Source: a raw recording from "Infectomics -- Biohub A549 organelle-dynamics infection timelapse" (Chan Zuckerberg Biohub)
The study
Live A549 human lung adenocarcinoma cells were filmed in 3D on Mantis, a combined label-free and light-sheet fluorescence microscope, in three conditions: uninfected (well B2), dengue virus at MOI 5 (B3) and Zika virus at MOI 5 (B4), with 81 fields each.

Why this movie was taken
It is one of the 81 dengue fields of well B3, part of a collection for comparing cell dynamics between conditions; it was not chosen for what it shows and may be uneventful. Left: fluorescence, green = CAAX-mScarlet (plasma membrane), magenta = H2B-IFP (nucleus). Right: label-free phase of the same field, one plane. No channel reports which cells are infected. 11 frames, 120 min apart, from 5 h to 25 h after infection (taking the archive's "hours post perturbation" as the first frame); 0.260 µm per pixel. Fluorescence is a projection that may not span the cells' whole depth, shown with gamma 0.7 and fixed contrast; the brightest parts can saturate. Bleaching, drift and focus are uncorrected. Fields of one well can overlap, so they are not independent replicates.

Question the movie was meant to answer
What, if anything, changes in the cells' shape, membrane, nuclei and number over these hours in a dengue-exposed well, and does it differ from the uninfected and Zika wells?

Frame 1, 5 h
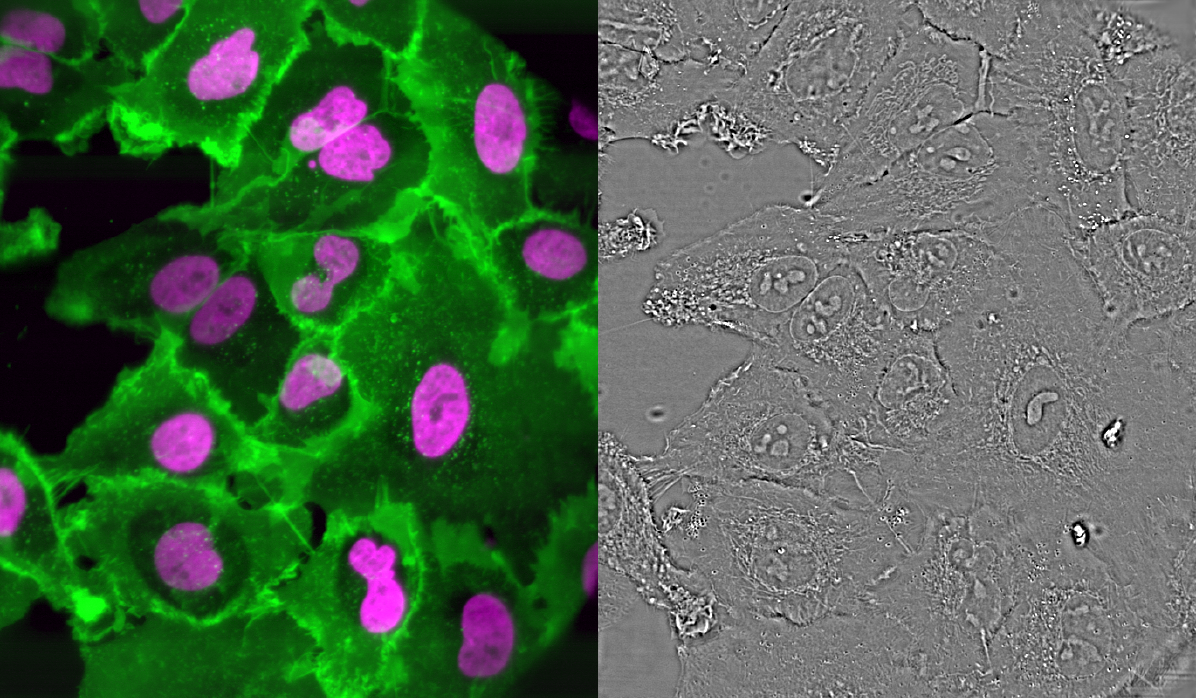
These A549 cells form a flat epithelial sheet, joined to their neighbours but with free edges along a cell-free gap. CAAX-mScarlet is lipid-anchored to the inner face of the plasma membrane, so it reports cell outlines, ruffles and overlaps, and its puncta are probably endocytic vesicles. H2B-IFP marks chromatin and would reveal mitosis or the condensation of dying nuclei. Phase adds nucleoli and the granular organelles around each nucleus.

Dengue is known to enter by endocytosis and replicate on remodelled ER membranes in the cytoplasm, with substantial release of new virus usually many hours later. At 5 h, infected cells would probably look much like uninfected ones, and no channel here identifies them.

The cells are well spread and in interphase: chromatin is decondensed, nucleoli exclude H2B and match the dense bodies in phase, and no mitotic figure is visible. Cells at the gap extend broad lamellae, and fine membrane fibres bridge some neighbours. Several nuclei are lobed or dumbbell-shaped, and a small H2B-positive body beside one nucleus is probably a micronucleus. Such irregularities occur in aneuploid cancer lines, so at this early time they serve as a baseline rather than evidence of infection.

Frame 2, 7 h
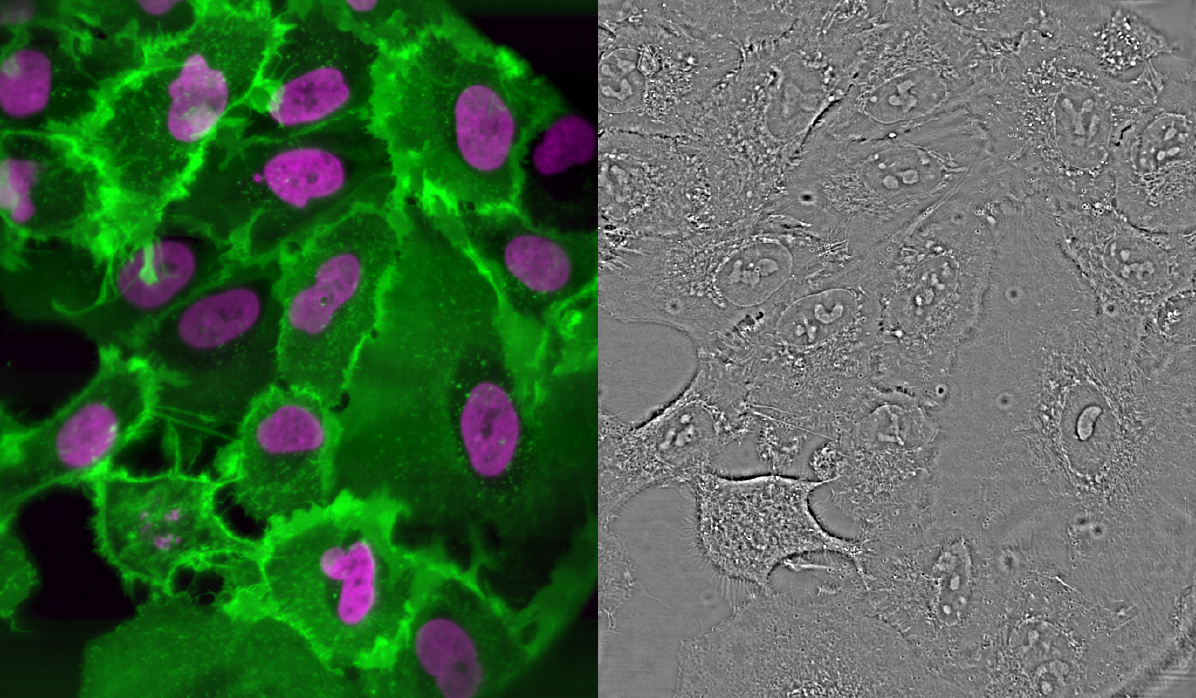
The sheet is migrating and closing its upper gap: cells from its far side have advanced with ruffled, CAAX-rich margins, and their membrane now overlaps the cells opposite. The paired nuclei beneath have moved apart, and the micronucleus stays with its original nucleus. One dumbbell nucleus has relaxed to an elongated form with a shallow waist, so at least some lobing is reversible, probably set by cytoskeletal squeezing as the cell changes shape.

The clearest change is below, where apparently the formerly broad cell with a large round nucleus has contracted into a thick, concave-sided body tethered by membrane fibres, opening gaps around it. Its smooth nucleus is gone: H2B is reduced to faint clumps, and phase shows no nuclear outline or nucleoli. This fits mitotic entry, with condensed chromosomes partly outside the projected depth. Early death is the alternative, though I see no obvious blebbing or fragmentation. Neighbours look healthy, so nothing here points to a virus-wide effect.

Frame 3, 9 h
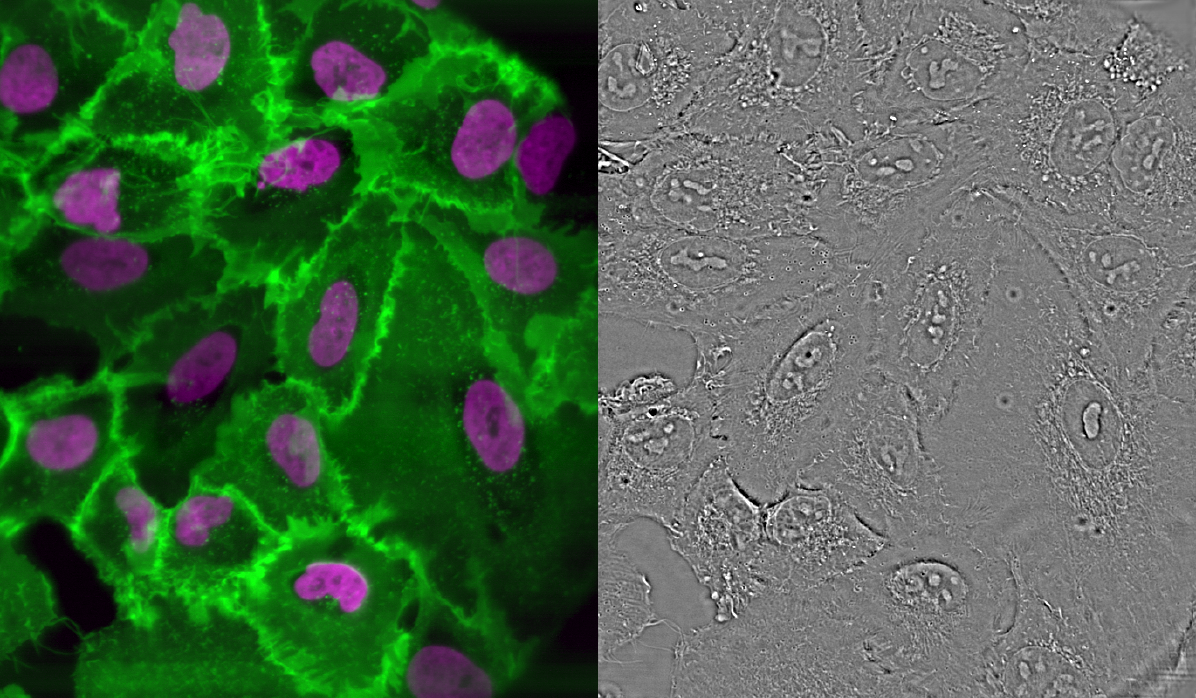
The contracted cell has left mitosis and appears to be dividing. Two smaller cell bodies now sit side by side in its place, pressed together along a CAAX-rich border and already flattening, each with its own compact, somewhat irregular nucleus. Phase shows nuclear outlines with dense bodies inside them, probably re-forming nucleoli, so both chromatin masses seem to have rebuilt their nuclear envelopes. This settles the earlier ambiguity in favour of mitosis over death. Segregation and furrow ingression fell between frames, but abscission is not shown: any thin bridge still joining the pair can't be resolved, and a furrow that is still joined can regress.

The sheet is also repairing the spaces left when that cell rounded up: the neighbour above, with weak CAAX signal, has spread into them, and its nucleus has elongated along the new axis. The waisted nucleus has relaxed further into a bean shape, and the lobed one beside the daughters is now kidney-shaped, supporting reversible deformation.

At least one cell in this dengue-exposed well can therefore pass through mitosis and segregate its chromosomes, though its infection status is unknown. I see no clear cell death.

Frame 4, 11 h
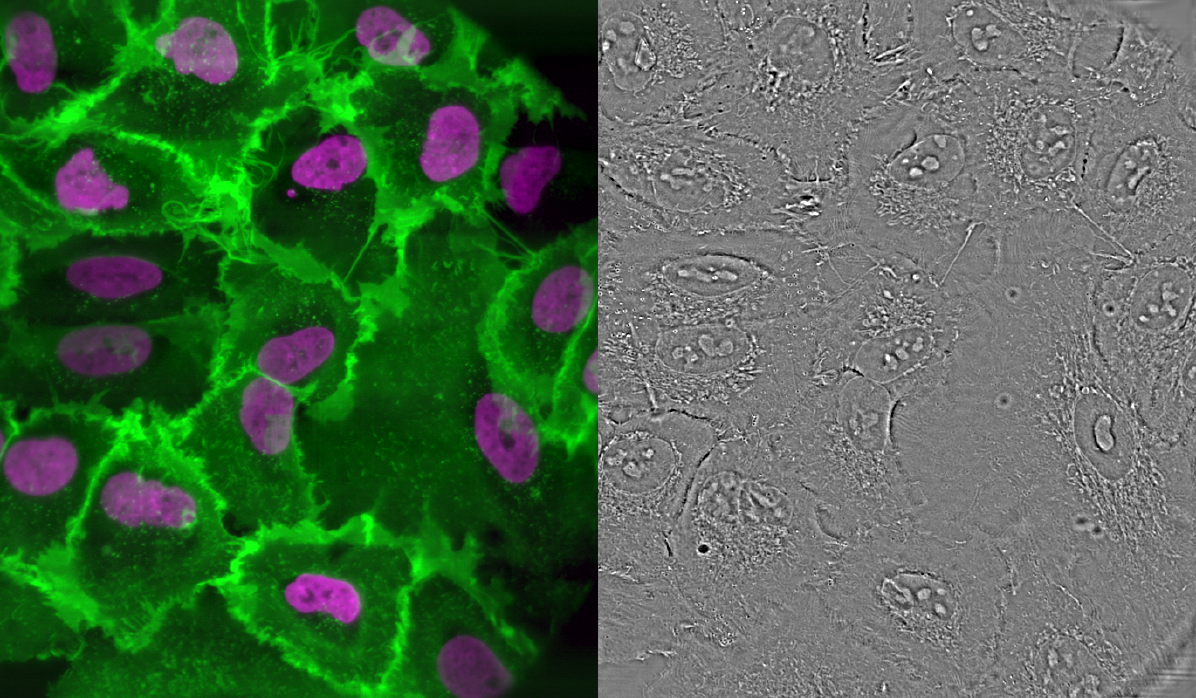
The pair seen at 9 h has not stayed apart. Where a CAAX-rich border separated two nuclei, one broad cell now spreads under a single outline, and CAAX runs flat from one nucleus to the other with no membrane ridge between them. Its chromatin forms one long, multilobed mass of about 290 µm², matching the two earlier nuclei together (about 133 and 156 µm²), and phase shows a crowded cluster of nucleoli. Most likely cytokinesis failed before abscission and the furrow regressed, leaving a binucleate cell with its nuclei pressed together or overlapping; daughter–daughter fusion is less likely, and overlapping daughters can't be excluded. Failed cytokinesis also happens in uninfected aneuploid lines, so one case can't be attributed to dengue.

Elsewhere the sheet keeps rearranging. The weak-CAAX neighbour has migrated into the adjacent gap beside a similarly dim cell, closing it, while a cell on the opposite side has pulled back, leaving thin retraction fibres. No clear death is visible.

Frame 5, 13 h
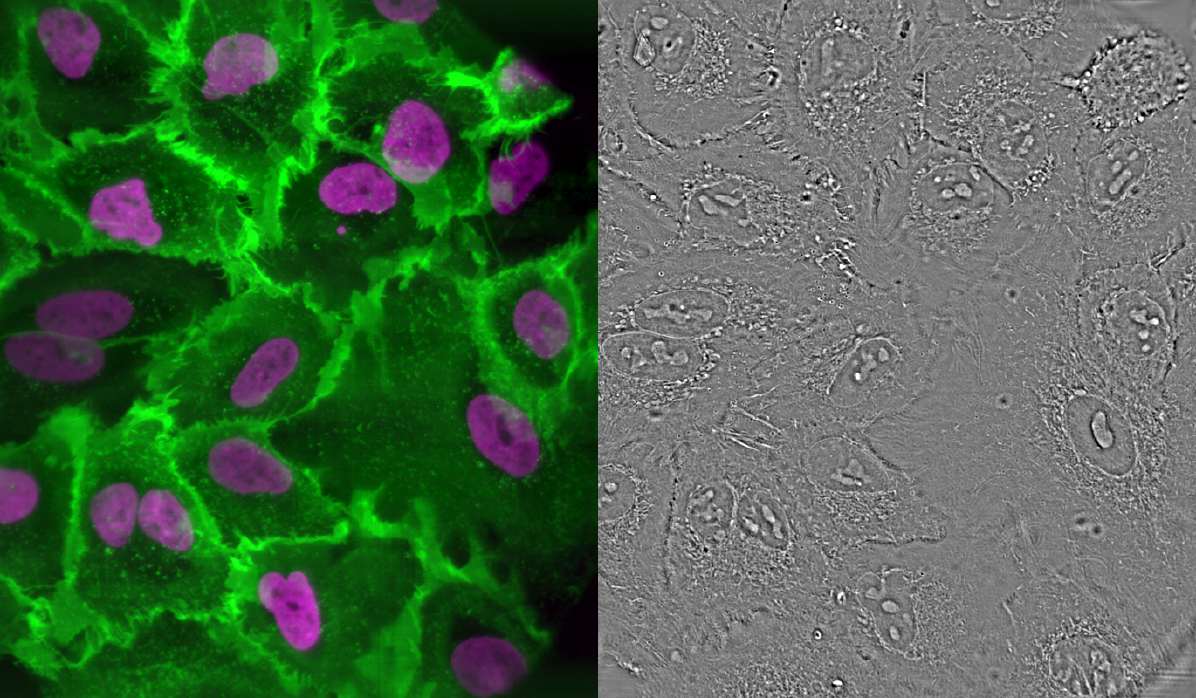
The cell that failed to complete division now looks clearly binucleate: its multilobed chromatin mass has resolved into two smooth, oval nuclei of similar size, lying side by side under one CAAX outline with no border between them, and phase shows nucleoli in each. This strengthens the reading of mitosis with failed cytokinesis; the crowded mass at 11 h was probably two touching or overlapping nuclei that have since rounded up and separated.

At the upper field edge, a small, contracted cell has appeared, with a ragged CAAX-rich margin, dim H2B, and coarse granules in phase with no clear nucleus. It may have moved in or retracted there. Early death and mitotic rounding both remain possible, so the next frames must decide.

Elsewhere the sheet keeps shuffling: two abutting neighbours have separated their nuclei, while the dim pair has drawn together. The micronucleus persists, and some lobed nuclei stay lobed, so not all deformation relaxes quickly. Most cells look healthy, without a shared change that would suggest infection.

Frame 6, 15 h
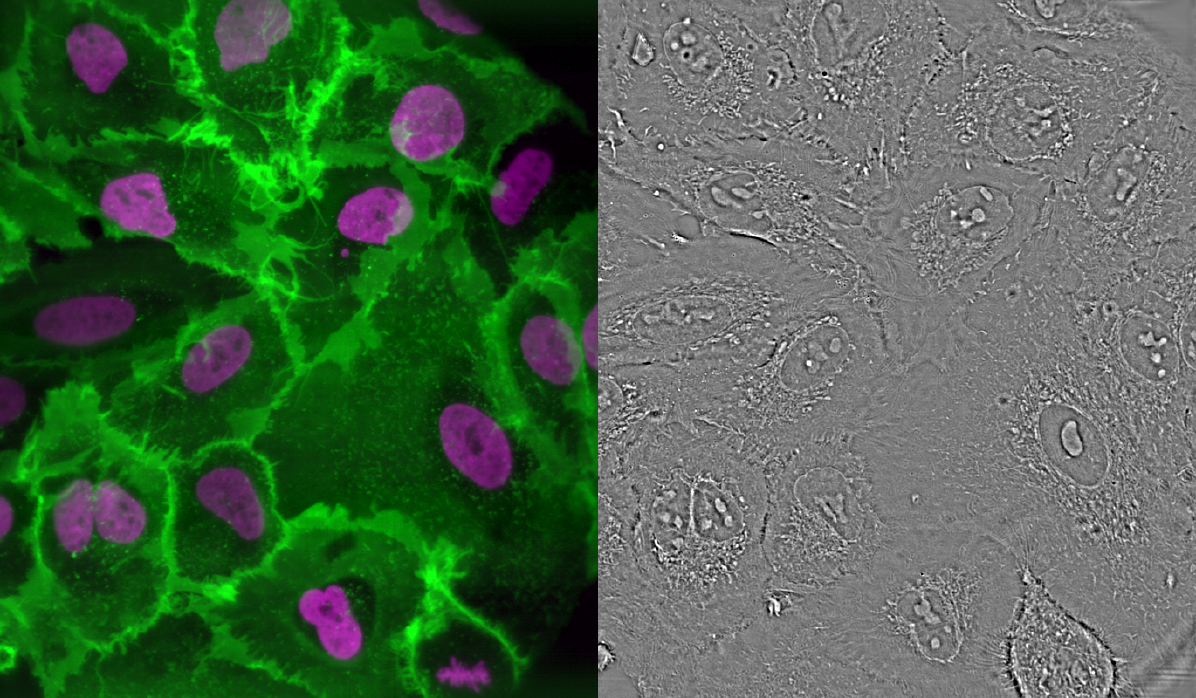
A second cell has entered mitosis: the cell at the lower edge, which had a smooth interphase nucleus and visible nucleoli at 13 h, now carries its H2B in a dense, ragged bar, as expected of a metaphase plate seen edge-on. Phase shows a contracted, thick body without a nuclear outline, and CAAX-rich fibres still tether its margin to the surroundings. Such fibres are known to help mitotic cells keep their footprint and respread. Mitotic entry therefore continues at 15 h, though this cell's infection status is unknown.

The binucleate cell remains one cell. Its nuclei have pressed together again, but no CAAX border separates them, further supporting failed cytokinesis.

Where several cells meet, broad lamellae now overlap and curled membrane fibres have accumulated, probably drawn out as neighbours slid past each other. The dim pair has separated. The contracted cell at the upper edge is gone and spread membrane occupies its place; whether it respread, left or detached is unresolved.

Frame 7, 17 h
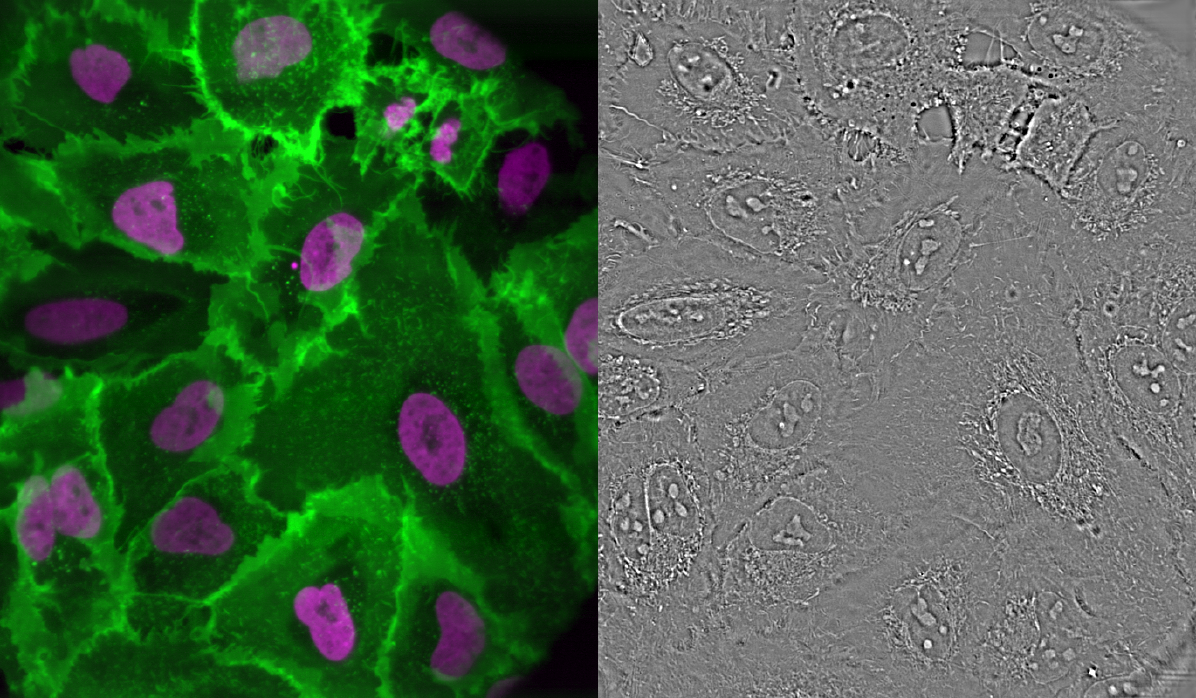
A third cell has gone through mitosis: the cell near the upper field edge, which had a large round nucleus at 15 h, is replaced by two small bodies, each with a compact, lobed H2B mass. Both are still contracted, with CAAX-rich membrane between and around them, and gaps have opened beside them. This fits late telophase or early G1. Apoptotic fragmentation is less likely given two similar, paired masses, but the earlier furrow regression means completed abscission can't be assumed.

The metaphase cell at the lower edge has left mitosis and flattened: its chromatin bar has given way to a kidney-shaped interphase nucleus with nucleoli in phase. Faint H2B at the frame edge may be its sister, so division is probable but unproven.

In the large central cell, the nucleolus has reorganised. One compact, sharply bounded body of about 16 µm² at 15 h is now a loose, reticulate patch with about half the phase contrast, its largest bright piece only 3 µm². Other nuclei keep crisp nucleoli, so defocus is an unlikely cause. Nucleolar stress and a normal cell-cycle change both remain possible; the cell is otherwise well spread.

The binucleate cell persists. Cells in this well are still cycling at 17 h, with no clear death; infection status remains unknown.

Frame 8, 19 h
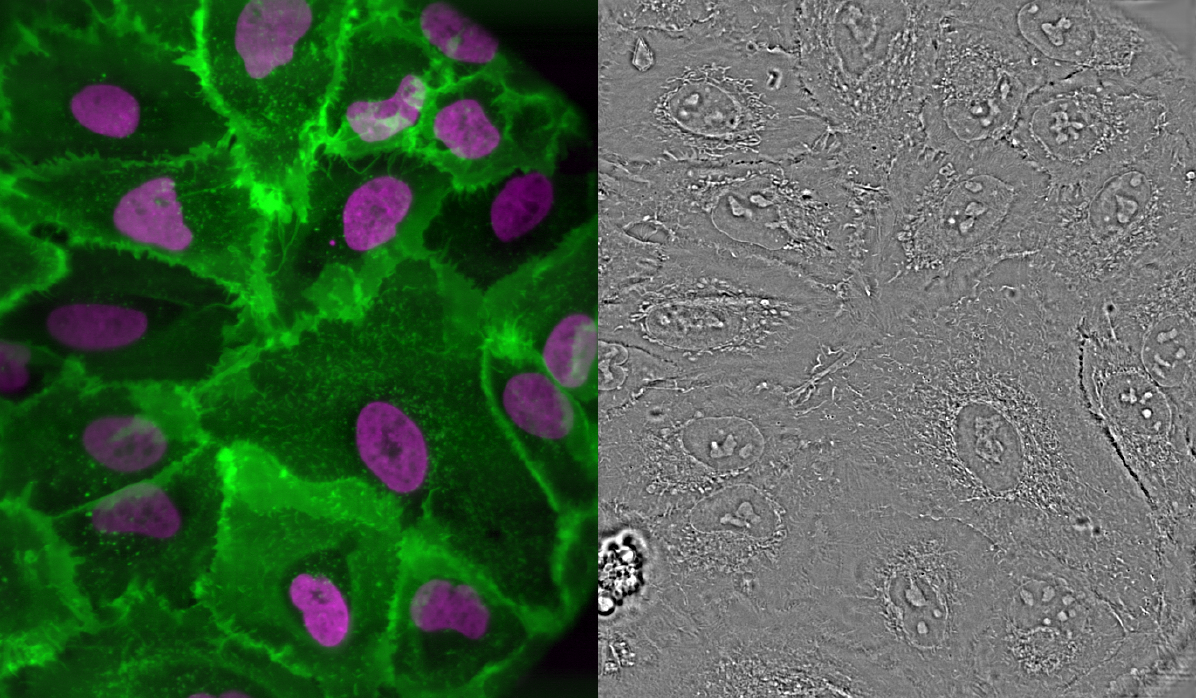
The pair that left mitosis near the upper margin has re-entered interphase: both cells have flattened, their compact chromatin has expanded into larger nuclei, and phase shows nucleoli in each. CAAX-rich membrane and a phase boundary run between them, so this division looks complete so far, though the earlier furrow regression is a reason to keep watching. One daughter nucleus is bent, probably from crowding during respreading.

The gaps around them have closed as the daughters spread and the cell beside them changed from broad and rounded to a wedge pushing between its neighbours, its nucleus elongating along the same axis.

The binucleate cell is no longer recognisable. Its neighbours have shifted toward the near field edge, so it may have migrated out. However, a refractile, granular body now lies near its former position, raising the possibility of death. That body has no clear H2B signal, so it could also be debris or a cell above the projected depth. One such body cannot establish a dengue effect; the other visible cells remain well spread, and the micronucleus persists.

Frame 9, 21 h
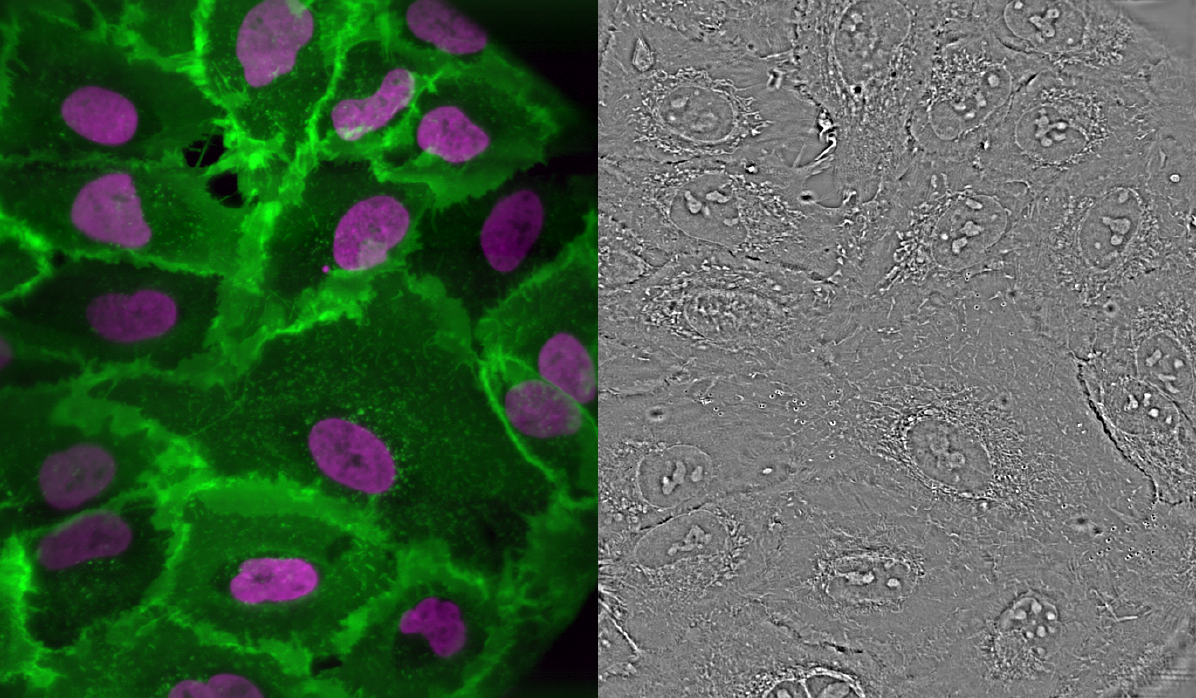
The sheet is exchanging neighbours: the large central cell has pushed a broad lamella between the cells on its left, which met at a tight corner at 19 h. Its nucleus has shifted and tilted the same way, as expected when the cytoskeleton repositions a nucleus during migration, and its nucleolar material stays loose and reticulate. The strongly H2B-positive cell below has rotated its nucleus by about a quarter turn. Near the upper wedge cell, a contact has opened into small gaps crossed by membrane fibres, probably because its neighbours pulled apart.

The two daughters near the upper field edge remain separate interphase cells, strengthening the case for completed division. In the dim cell left of centre, the nucleoli have become indistinct and the nuclear outline blurred; this could be early prophase or a slight change of focus.

At the lower edge, two abutting nuclei with distinct phase outlines are partly in view. They probably belong to another cell entering from below, because reaching this place would have needed the missing binucleate cell to travel about 60 µm in two hours, when most nuclei move under 17 µm. Its fate is therefore unknown. The refractile body has gone, so it was probably loose debris or a detached cell.

One lower nucleus has become smaller and more indented, but its nucleoli persist and it has not fragmented. No shared change suggests a dengue effect.

